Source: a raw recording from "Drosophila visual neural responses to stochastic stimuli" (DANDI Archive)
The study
The authors altered ion channel expression in single cell types of the Drosophila motion-detection circuit to ask how the timing of excitatory and inhibitory inputs relates to the speed tuning of the direction-selective T4 (light edges) and T5 (dark edges) cells. CT1 is an amacrine cell that inhibits T4.

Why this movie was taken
It is one of many recordings, apparently a genetic control (label T4T5_GC6f_CT1: CT1 driver, no manipulation; inferred from the label only). The optic lobe of a living female was imaged by two-photon microscopy (930 nm); T4/T5 express GCaMP6f, brighter when calcium rises. Left: fluorescence, fixed contrast. Right: dF/F against each pixel's 25th percentile in this clip, black -100%, white +671.7%. The clip covers 0-59.69 s, the start of a longer recording (raw frames 1-780 of 12762), 4 raw frames averaged per frame, about 0.31 s apart at the stated 13 Hz (a header says 3 Hz, taken as an error). Scale and orientation are unknown. Visual stimuli were used in the session, but their timing and content here are not stored. Horizontal stripes or uniform flicker are probably stray stimulus light. 266 raw frames were shifted back by over 8 px, leaving black margins and possible jumps; bleaching is uncorrected.

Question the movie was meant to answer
Does T4/T5 calcium change during the session in a control fly, and if so where and when?

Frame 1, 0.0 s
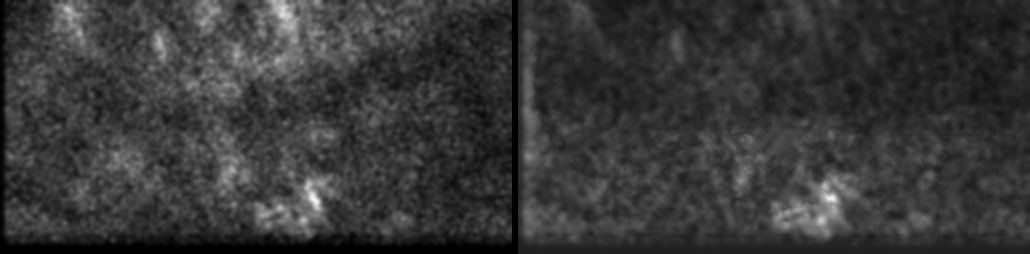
T4 and T5 cells compute the direction of local motion, T4 for moving light edges and T5 for dark ones. From other work, T4 dendrites in the medulla and T5 dendrites in the lobula each sample a few neighbouring columns, combining excitation with offset, differently timed inhibition, part of it GABAergic from CT1. Preferred motion depolarises the cell and opens calcium channels; its axon terminal lies in one of four lobula plate layers, one per direction. GCaMP6f reports the resulting calcium over hundreds of milliseconds, so this movie shows T4/T5 output, not CT1 activity itself. With CT1 apparently unmanipulated, the fly should show the normal circuit's responses.

At the start, most T4/T5 processes are near their low-calcium baseline, but one compact cluster of neurites at the edge of the imaged strip is already active: it is bright in raw fluorescence and stands out strongly in dF/F. Its patchy, elongated shape suits a few neighbouring terminals or dendrites, probably driven by a local stimulus or spontaneously. Processes at the opposite edge are also bright but barely raised in dF/F, so their brightness is mostly resting signal, from more indicator or higher baseline calcium. Tissue movement could contribute to the cluster's signal; later frames will test this.

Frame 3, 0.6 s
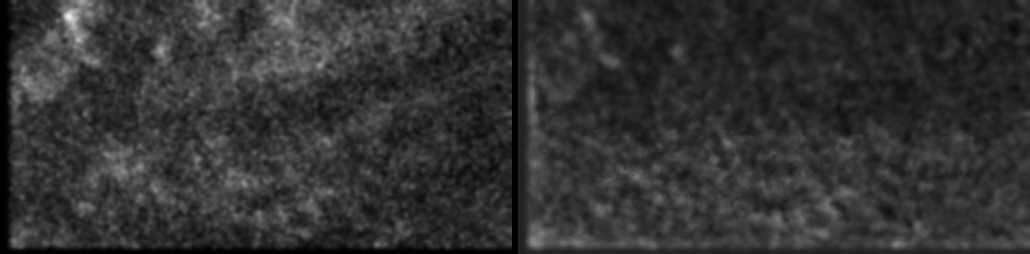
The active T4/T5 cluster has lost its signal: its neurites were the strongest dF/F feature at the start and by 0.6 s are barely distinguishable from their neighbours. If this is calcium, the cells' drive ended, their calcium channels closed, and pumps and buffers cleared the ion. Loss within about 0.6 s is compatible with GCaMP6f decay known from other work, and would suit a brief local response rather than sustained firing up of the whole array.

Tissue movement remains a serious alternative. Resting processes at the opposite edge also changed shape and brightness, one of them fading, as if the focal plane had shifted slightly. An abrupt signal loss across the cluster's half of the field midway hid even resting neurites there, so the decay cannot be timed. A thin process near the opposite edge is slightly raised in dF/F, but too weakly to call a response. No replacement cluster has appeared.

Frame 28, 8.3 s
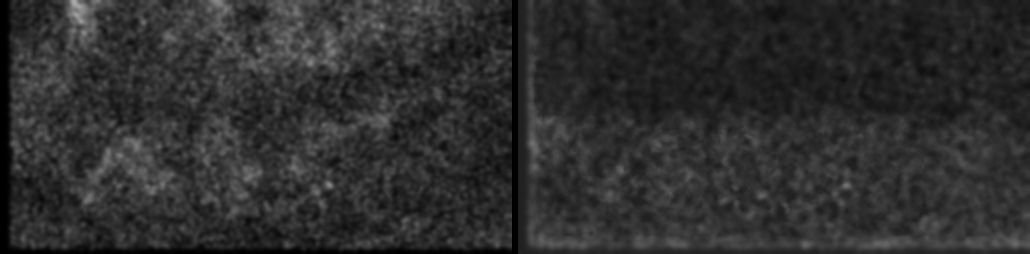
Most T4/T5 processes stay near baseline, and activity, if present, is local and short-lived. At 3.1 s a small group of neurites in the half of the field that held the first cluster brightens in both fluorescence and dF/F, then is back among its neighbours by 4.3 s. A few columns briefly receiving net excitation would look like this, with calcium cleared within about a second, but one weak appearance cannot exclude tissue movement.

A second change is slower. Beside the bright resting processes at the opposite edge, a patch of neurites still clear at 3.1 s fades by 4.3 s and is barely distinct from 5.8 s on, while the brightest process next to it persists. This outlasts typical GCaMP6f decay, so either calcium is falling gradually or, more likely, the neurites are leaving the focal plane. The straight-edged dF/F step across the field crosses the anatomy where coverage ended at 6.2 s, so it probably reflects a baseline lowered by blanked frames, not a population response.

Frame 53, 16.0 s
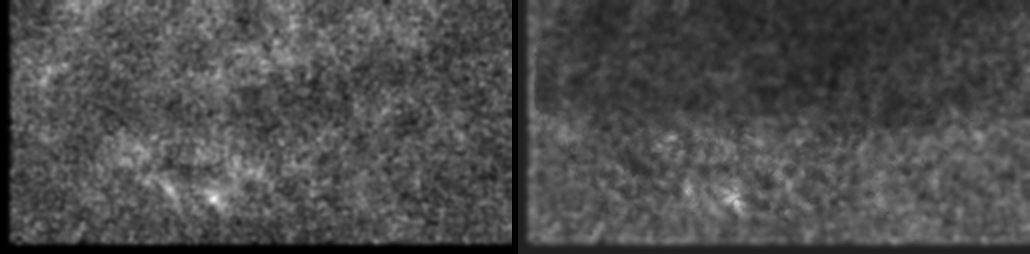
T4/T5 groups across the field now become active one after another, so activity crosses the array, as an edge moving over retinotopic columns would produce. An oblique chain of bright spots, probably terminals or dendritic tufts, is raised at 10.2–10.8 s. As it weakens, two neurites converging in an inverted V brighten at 11.1 s, with a group at the near end of the strip that stays bright at 11.4 s. From there a second row of groups peaks in order toward the other end between 11.7 and 13.8 s, each strongly bright for under a second. The tissue stays nearly in place, so movement cannot explain the advance. The shift at 13.5 s hides only one end; the active group had already moved on by 12.9 s.

Background brightness rises from about 9 s by a similar absolute amount in dim and bright tissue, so it is added light rather than calcium. The display was probably brightening, and a light edge, which excites T4, is a likely drive. Focus may also drift, since the bright process at the opposite edge fades by 12.3 s. By 14.8 s the sweep is over, and at 16.0 s one group in the second row is weakly raised again.

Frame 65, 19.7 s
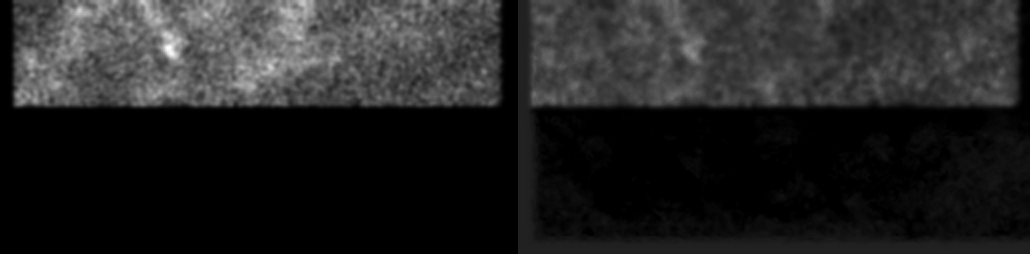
T4/T5 neurites in two neighbouring places brighten in turn, suggesting staggered calcium rises in separate small groups of columns. The weak group seen at 16.0 s was the start of this: it peaks near 16.6 s and then weakens without disappearing. By 17.8 s a second, curved group has lit up beside it and stays bright through 19.1 s. Because the first group holds its place meanwhile, sideways movement cannot explain the second.

Bright for over a second, the second group probably received repeated or sustained excitation. It lies on a patch that is already brighter than its surroundings at rest, but its contrast grows about threefold, so resting signal is the smaller part. The background light is nearly steady, so a sweeping edge is not an obvious cause. Resting processes at the opposite edge also faintly re-emerge, so a focus shift bringing bright neurites into plane remains a real alternative.

At 19.7 s blanked frames remove both groups from view, so this is not calcium decay. The covered half keeps its place, and a compact process there, near background at 18.8 s, is now bright, by a new calcium rise or by refocusing.

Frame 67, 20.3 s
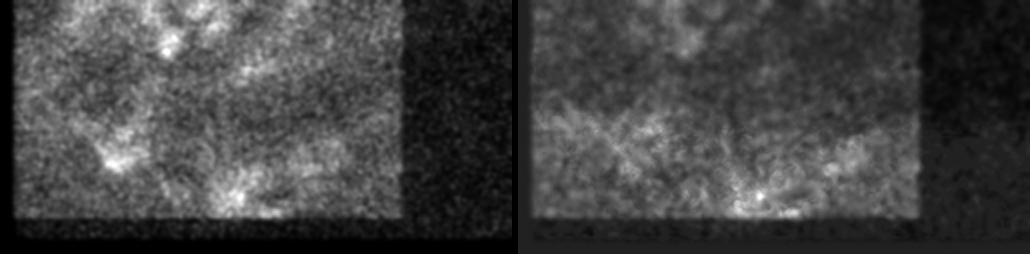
The two T4/T5 groups that were active before the field was blanked are still active, so their columns have probably kept receiving net excitation for several seconds. The curved group, now more V-shaped, and the compact group near the strip's margin lie at their earlier sites. Both look weak at 20.0 s because that average includes blanked frames, and the general brightening of this half by 20.3 s is coverage returning, not recruitment of the population. The compact group is at most slightly brighter than at 19.1 s and borders the coverage edge, so a further calcium rise there is possible but small.

In the half that stayed covered, the process that appeared by 19.7 s holds its place, is brightest at 20.0 s and is dimmer and more diffuse at 20.3 s. Its dF/F is several-fold above baseline at the peak, more than the stray light adds around it. That favours a brief calcium rise, though focal drift could still contribute.

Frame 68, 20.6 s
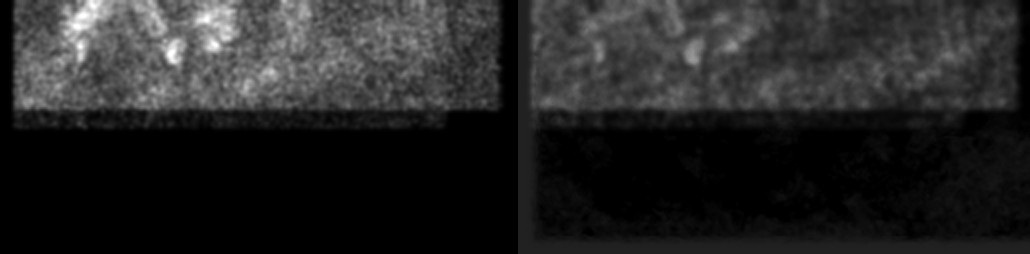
The two T4/T5 groups active at 20.3 s cannot be followed, because the half of the field that holds them is blanked. Their loss says nothing about calcium clearance, so whether they are still active remains open.

In the half still covered, several neurites become brighter and sharper within about 0.3 s. The process followed since 19.7 s is compact again at the same place, its neighbour brightens, and an elongated group farther along brightens too. Calcium has probably risen in a few columns: dF/F at these neurites is roughly two- to threefold above baseline, well above the broad increase that stray light gives the whole half. Because this half is rarely blanked, its dF/F can be trusted more than the values measured across the field. Refocusing could still sharpen several neurites at once, but the neuropil around them stays recognisable and close to its usual position, so they are unlikely to be other neurites carried in by a large sideways movement.

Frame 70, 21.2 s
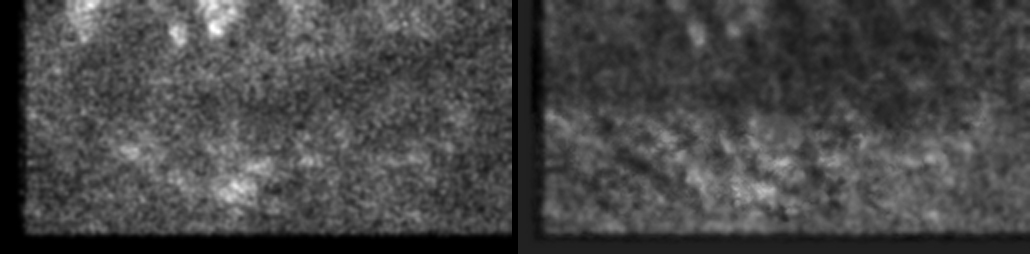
One of the earlier T4/T5 groups is still active, while its neighbour has weakened. As the blanked half is covered again at 21.2 s, the patchy bright group there lies where the compact marginal group was at 20.3 s, so net excitation of these columns has probably been repeated or prolonged. The curved group beside it is now little brighter than its resting patch, which suits calcium clearance, although the blanked frames hide when it happened.

In the half that stayed covered, the three bright processes persist. The compact one blurs at 20.9 s and is sharp but smaller and dimmer at 21.2 s. Such quick blurring suits movement or averaging of misaligned frames, but falling calcium may add to the dimming.

dF/F is raised across the whole newly covered half, with a step where coverage had ended at 20.6 s. Blanked frames have lowered the baseline there, so dF/F from this half, including the several-fold rise at 12.3 s, is inflated.

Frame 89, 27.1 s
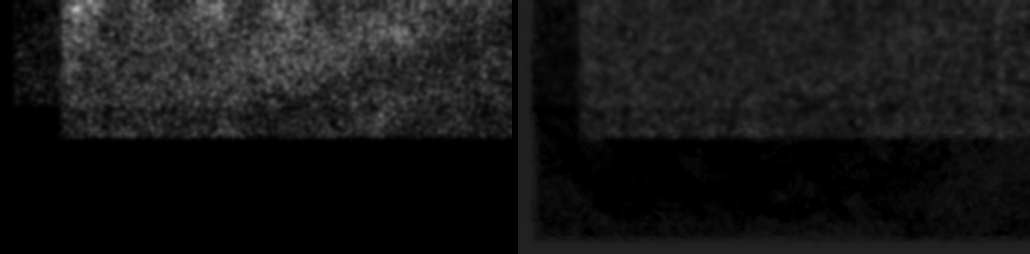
A long-active T4/T5 group gives a last calcium rise and then falls quiet, while activity appears in turn at other sites. The patchy group seen at 21.2 s sharpens by 22.2 s, peaks at 22.5 s and forms a V by 23.1 s, when a second group farther along also stands out. A group at the near end of the strip is bright at 23.4 s. By 24.0 s the V has narrowed to one elongated process and the second group has faded, but it returns and is brightest at 24.9 s, while the V's site is near rest. Net excitation reaching different columns at different moments would produce this.

Background light falls from about 20.6 to 26 s, over neuropil and neurites alike, so the display was probably darkening. A dark edge, which excites T5, could drive the later groups, although here the order is not a clean sweep. The opposite-edge processes fade by 23.1 s, so focal drift may contribute to some losses.

At 26.2 s that half is covered, yet both groups are gone, so calcium clearance is plausible. By 27.1 s another shift blanks this half, which says nothing about calcium.

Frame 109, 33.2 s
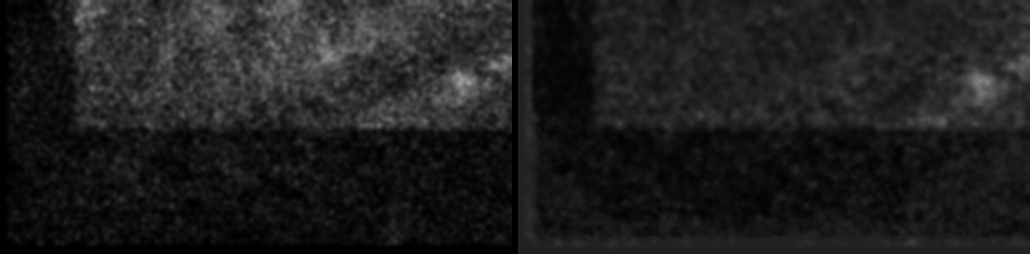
T4/T5 cells now show their most sustained activity so far in the half that stays covered, suggesting that a few neighbouring columns received repeated or prolonged excitation. A branched group, one thick process with finer side branches, is absent at 27.1 s, bright by 28.0 s, and holds its form and near-saturated brightness until 30.2 s. It then declines slowly, leaving only a faint trace in place at 32.3 s. Lasting over three seconds, the signal outlives a single brief GCaMP6f transient, so calcium entry probably continued before clearance took over. The background light is steadily low throughout, so no change on the display is evident as its cause. Nearby neurites also sharpen around 29.2 s, so refocusing may contribute.

The covered neuropil stays close to its usual place although the other half is blanked, so these are not the V-shaped neurites displaced. Their dF/F, about two- to threefold above baseline, is measured where blanking is rare and is reasonably reliable.

By 33.2 s a compact group farther along is strongly raised in fluorescence and dF/F at a site that was at background at 32.6 s, possibly the next columns excited.

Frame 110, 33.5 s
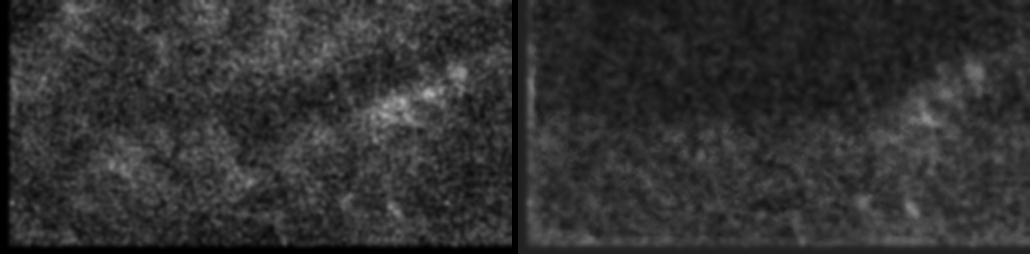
Activity is spreading along a row of neighbouring T4/T5 neurites. They form an oblique chain of bright spots, as terminals or dendritic tufts in adjacent columns would, reaching back from the compact group seen at 33.2 s. That group holds its place and has already begun to dim, while a chain spot next to it, in tissue covered both times, has risen about threefold in contrast over the same 0.3 s. This order favours calcium entering successive columns, the first beginning to clear as the next are excited.

Registration also uncovered the other half in this step, so the lower part of the chain may simply have been hidden, and a bright streak at the old coverage edge suggests some of it was already lit. The covered tissue did not move appreciably, however, so the two groups can be matched. The broad dF/F increase in the uncovered half reflects its lowered baseline, not T4/T5 recruitment; two small spots there may be weakly active.

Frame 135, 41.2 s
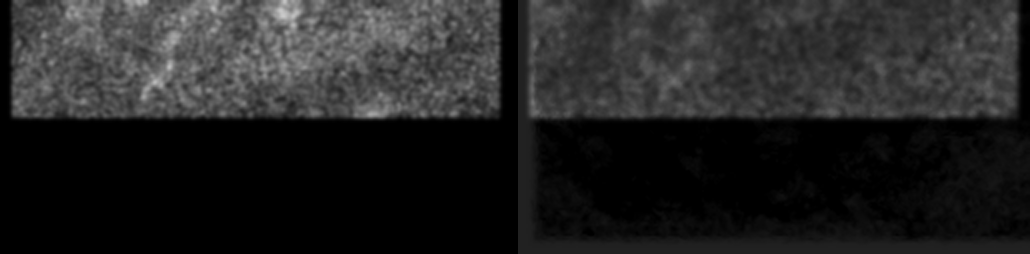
T4/T5 activity sweeps across the array, as an edge crossing successive retinotopic columns would produce. The chain seen at 33.5 s brightens along its length at 33.8–34.2 s, its near end and neighbouring branches take over at 34.5 s, and two thick neurites converging in an inverted V saturate the display at 34.8 s. As these fade, weaker neurites beyond them are raised at 35.1 s, and a group at the end of the strip peaks at 35.7 s. Each site is bright for less than about a second. Registration barely changes and a weak trace of the V keeps its form at 36.0 s, so calcium entry and clearance explain the sequence better than movement. The V has the shape and place of the one active at 11.1 s, so the same neurites were probably excited again, in the same order after the chain.

Background light climbs from about 33 s throughout this interval, as the display would if it were brightening, so a light edge acting on T4 is a likely drive.

From 37.5 s blanked frames hide the active sites. In the covered half, a thin process is distinct at 38.8 s and 41.2 s with modest dF/F, suggesting mostly resting signal.

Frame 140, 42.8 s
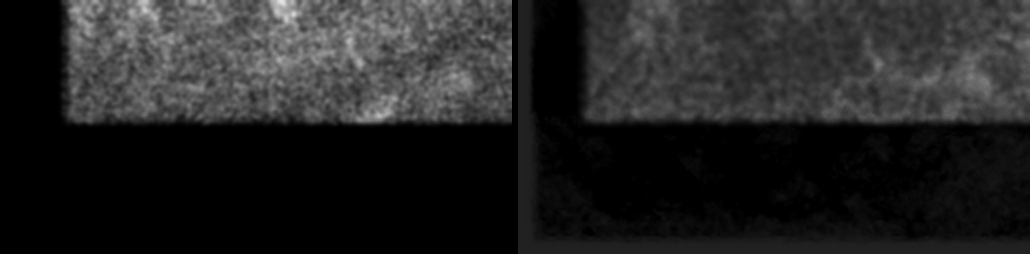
T4/T5 cells in the covered half show only local changes, with nothing like the sweep at 33.5–35.7 s. A compact process at the strip's margin brightens by 41.5 s, stays bright at 41.8 s with fine branches leading from it, then dims by 42.2 s while a neighbouring process becomes clearer. Its dF/F grows from little above its surroundings at 40.9 s to about twofold above baseline at 41.8 s, so a brief calcium rise in one column and then another is possible. Refocusing of bright neurites remains an alternative: the thin process seen at 41.2 s fades into background by 41.8 s.

Farther along, small neurites and a diffuse patch are modestly raised in dF/F by 42.2 s and still detectable at 42.8 s. They may carry a weak calcium signal, probably from a few cells, but their pattern varies between frames. The V that was active at 34.8 s remains hidden. Frames change coverage at 42.8 s, but the visible neuropil keeps its place.

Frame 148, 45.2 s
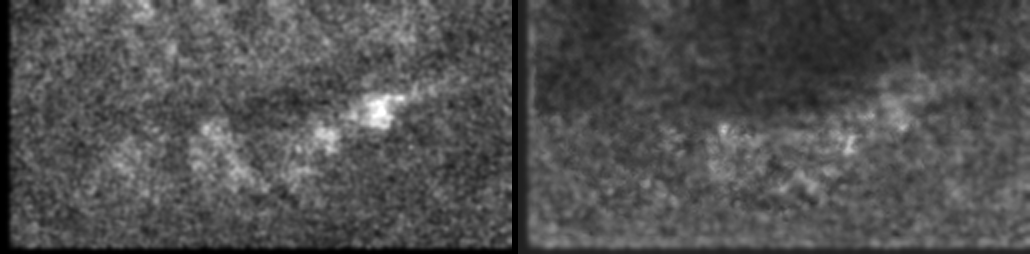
A small row of neighbouring T4/T5 neurites becomes more active and stays so for about two seconds, as repeated or prolonged net excitation of a few columns could produce. Its main spot, faint at the coverage edge at 42.8 s, is much brighter by 43.7 s. Those two frames share nearly the same registration, so sideways movement is a poor explanation. The spot peaks near 44.0 s, dims slightly and remains bright at 45.2 s, with weaker spots in line beside it. Place and shape match the chain seen at 33.5 s, so these are probably the same neurites. The background light is nearly steady while they brighten, so no sweep of the display is evident as the cause.

By 45.2 s the inverted V some columns along has brightened where only a faint trace showed at 44.3 s, although its site was covered then. The chain stays bright meanwhile, favouring a separate, later calcium rise over a shift of the whole focal plane; tilt of the tissue could still contribute. The chain's main spot reaches about five times its resting contrast, so little of its brightness is resting signal. Two sites cannot establish a direction of motion.

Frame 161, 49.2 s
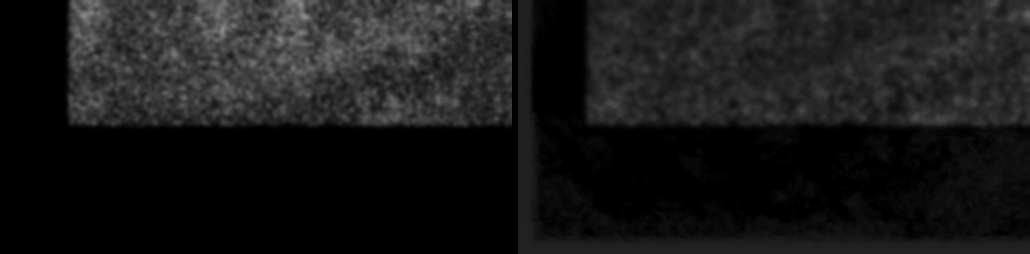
T4/T5 activity moves from the chain to neighbouring groups and on toward the end of the strip before the row quiets, as net excitation reaching successive columns would produce. At 45.8 s the chain and the inverted V sharpen, while an isolated rod-like neurite lights up at a site near background at 45.2 s. By 46.5 s the rod leaves only a faint trace, the chain's main spot has dimmed, and two converging neurites below the chain saturate. They are not those of the 34.8 s burst, whose place and shape match the V. The V stays bright until 47.1 s. By 47.4 s chain and V are weak, and at 47.7 s a compact group and a thin process beyond the V are raised in both fluorescence and dF/F, then fade by 48.3 s. The sites change independently in nearly steady tissue, so a uniform sideways or focus shift cannot explain them.

Background light begins to fall near 46 s and keeps falling until about 50 s, as if the display darkened, so a dark edge acting on T5 is a possible drive for the later steps. A faint dF/F patch at 48.6 s is too weak to call a response; blanked frames at 49.2 s then hide these sites.

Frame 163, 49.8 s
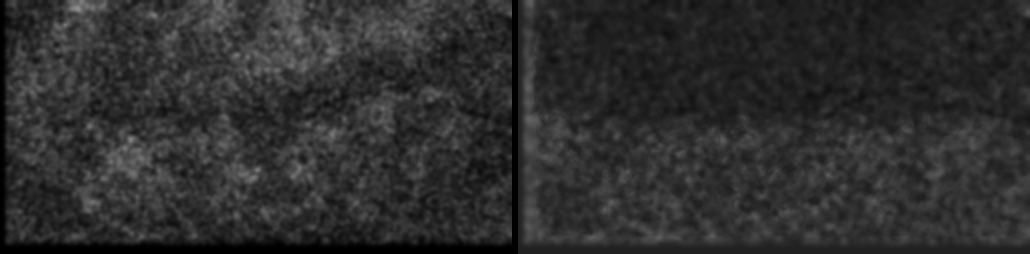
T4/T5 cells remain quiet after the burst at 46.5 s, with no group of neurites showing a new calcium rise. Registration jumps back by 49.5 s and uncovers the half hidden at 49.2 s, where only faint, diffuse patches appear, without the saturated converging neurites, the sharp chain or the V. None of these patches stands out in dF/F, so they are probably resting signal from indicator-filled neuropil. This fits the earlier calcium rises having cleared, with no renewed net excitation strong enough to detect. The processes are blurred in both halves, however, so active neurites could also lie outside the focal plane.

The patches become slightly clearer by 49.8 s, but this whole half brightens together, more likely because the 49.5 s average still included partly blanked frames than because the T4/T5 population was recruited. Its evenly raised dF/F, ending in a straight step at the old coverage limit, again reflects the lowered baseline.

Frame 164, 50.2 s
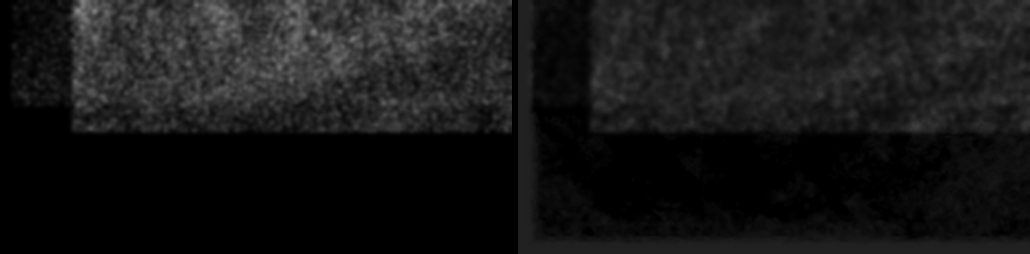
T4/T5 cells show no identifiable local calcium rise here, so the quiet after the 46.5 s burst seems to continue wherever they can still be seen. Blanked frames at 50.2 s remove the half that held the chain, V and converging neurites. The loss of its faint patches therefore says nothing about calcium clearance.

In the half still covered, the neuropil is grainy and diffuse, without the sharp spots or branches that marked earlier activity. Its fluorescence is within a few per cent of that at 49.8 s, and the small difference ends at straight coverage edges rather than following neurites. The neuropil keeps nearly its usual place, so a slight offset and the change in coverage are enough to account for it. There is no sign of a population-wide calcium rise. The fine neurites remain blurred, so active ones may lie out of focus.

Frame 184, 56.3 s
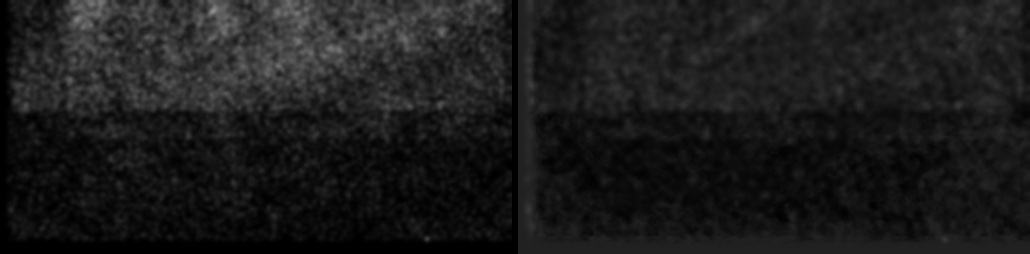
One small T4/T5 group becomes strongly active and then falls silent, ending the quiet that followed the 46.5 s burst. As registration uncovers the hidden half, a compact neurite with a short side branch is already raised by 51.1 s at a site that was quiet at 49.8 s, so its activity began in between. After a dip near 51.4 s it is brighter and more branched at 52.3 s, with dF/F far above its surroundings, and by 53.2 s it is gone. The diffuse resting patches elsewhere in this half stay in place and similarly clear, making sideways movement or a general focus change a poor explanation. Net excitation of one or a few columns probably continued or repeated over nearly two seconds, then ended, and calcium cleared within about 0.6 s. The background light is steadily low, so no change on the display is evident as the cause.

By 55.4 s a weaker curved group some columns away rises modestly in both fluorescence and dF/F, perhaps another local response. It cannot be followed, because the dimming of this half at 56.3 s ends at straight edges, probably from averaging partly blanked frames rather than from calcium falling.

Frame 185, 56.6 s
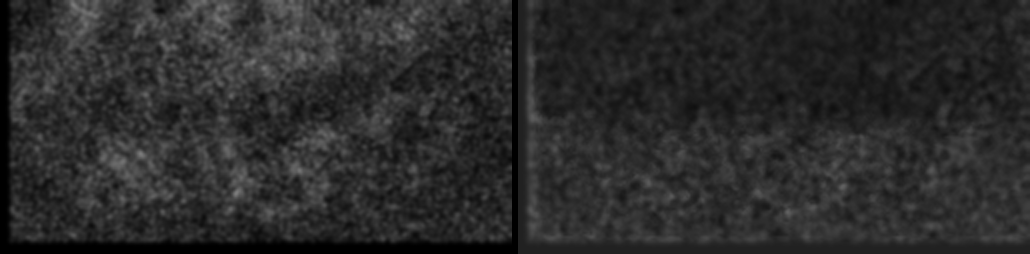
T4/T5 cells show no new local calcium rise here. The half of the field that dimmed at 56.3 s is clear again 0.3 s later, and its neurites reappear only as faint, diffuse patches, probably resting signal from indicator-filled neuropil. None forms the sharp spots or branches that marked the active group at 52.3 s. This quick, general return supports partly blanked frames, not falling calcium, as the cause of the dimming. The evenly raised dF/F, ending at the old coverage step, again reflects this half's lowered baseline, not recruitment of the T4/T5 population.

The weak curved group seen at 55.4 s cannot be picked out securely. Its calcium may have cleared in the intervening second, but the neurites are blurred enough that a focus change could also hide it.

Neuropil in the opposite half keeps almost the same overall brightness, with small changes only where coverage or position shifted slightly, so nothing there indicates calcium entry or clearance.

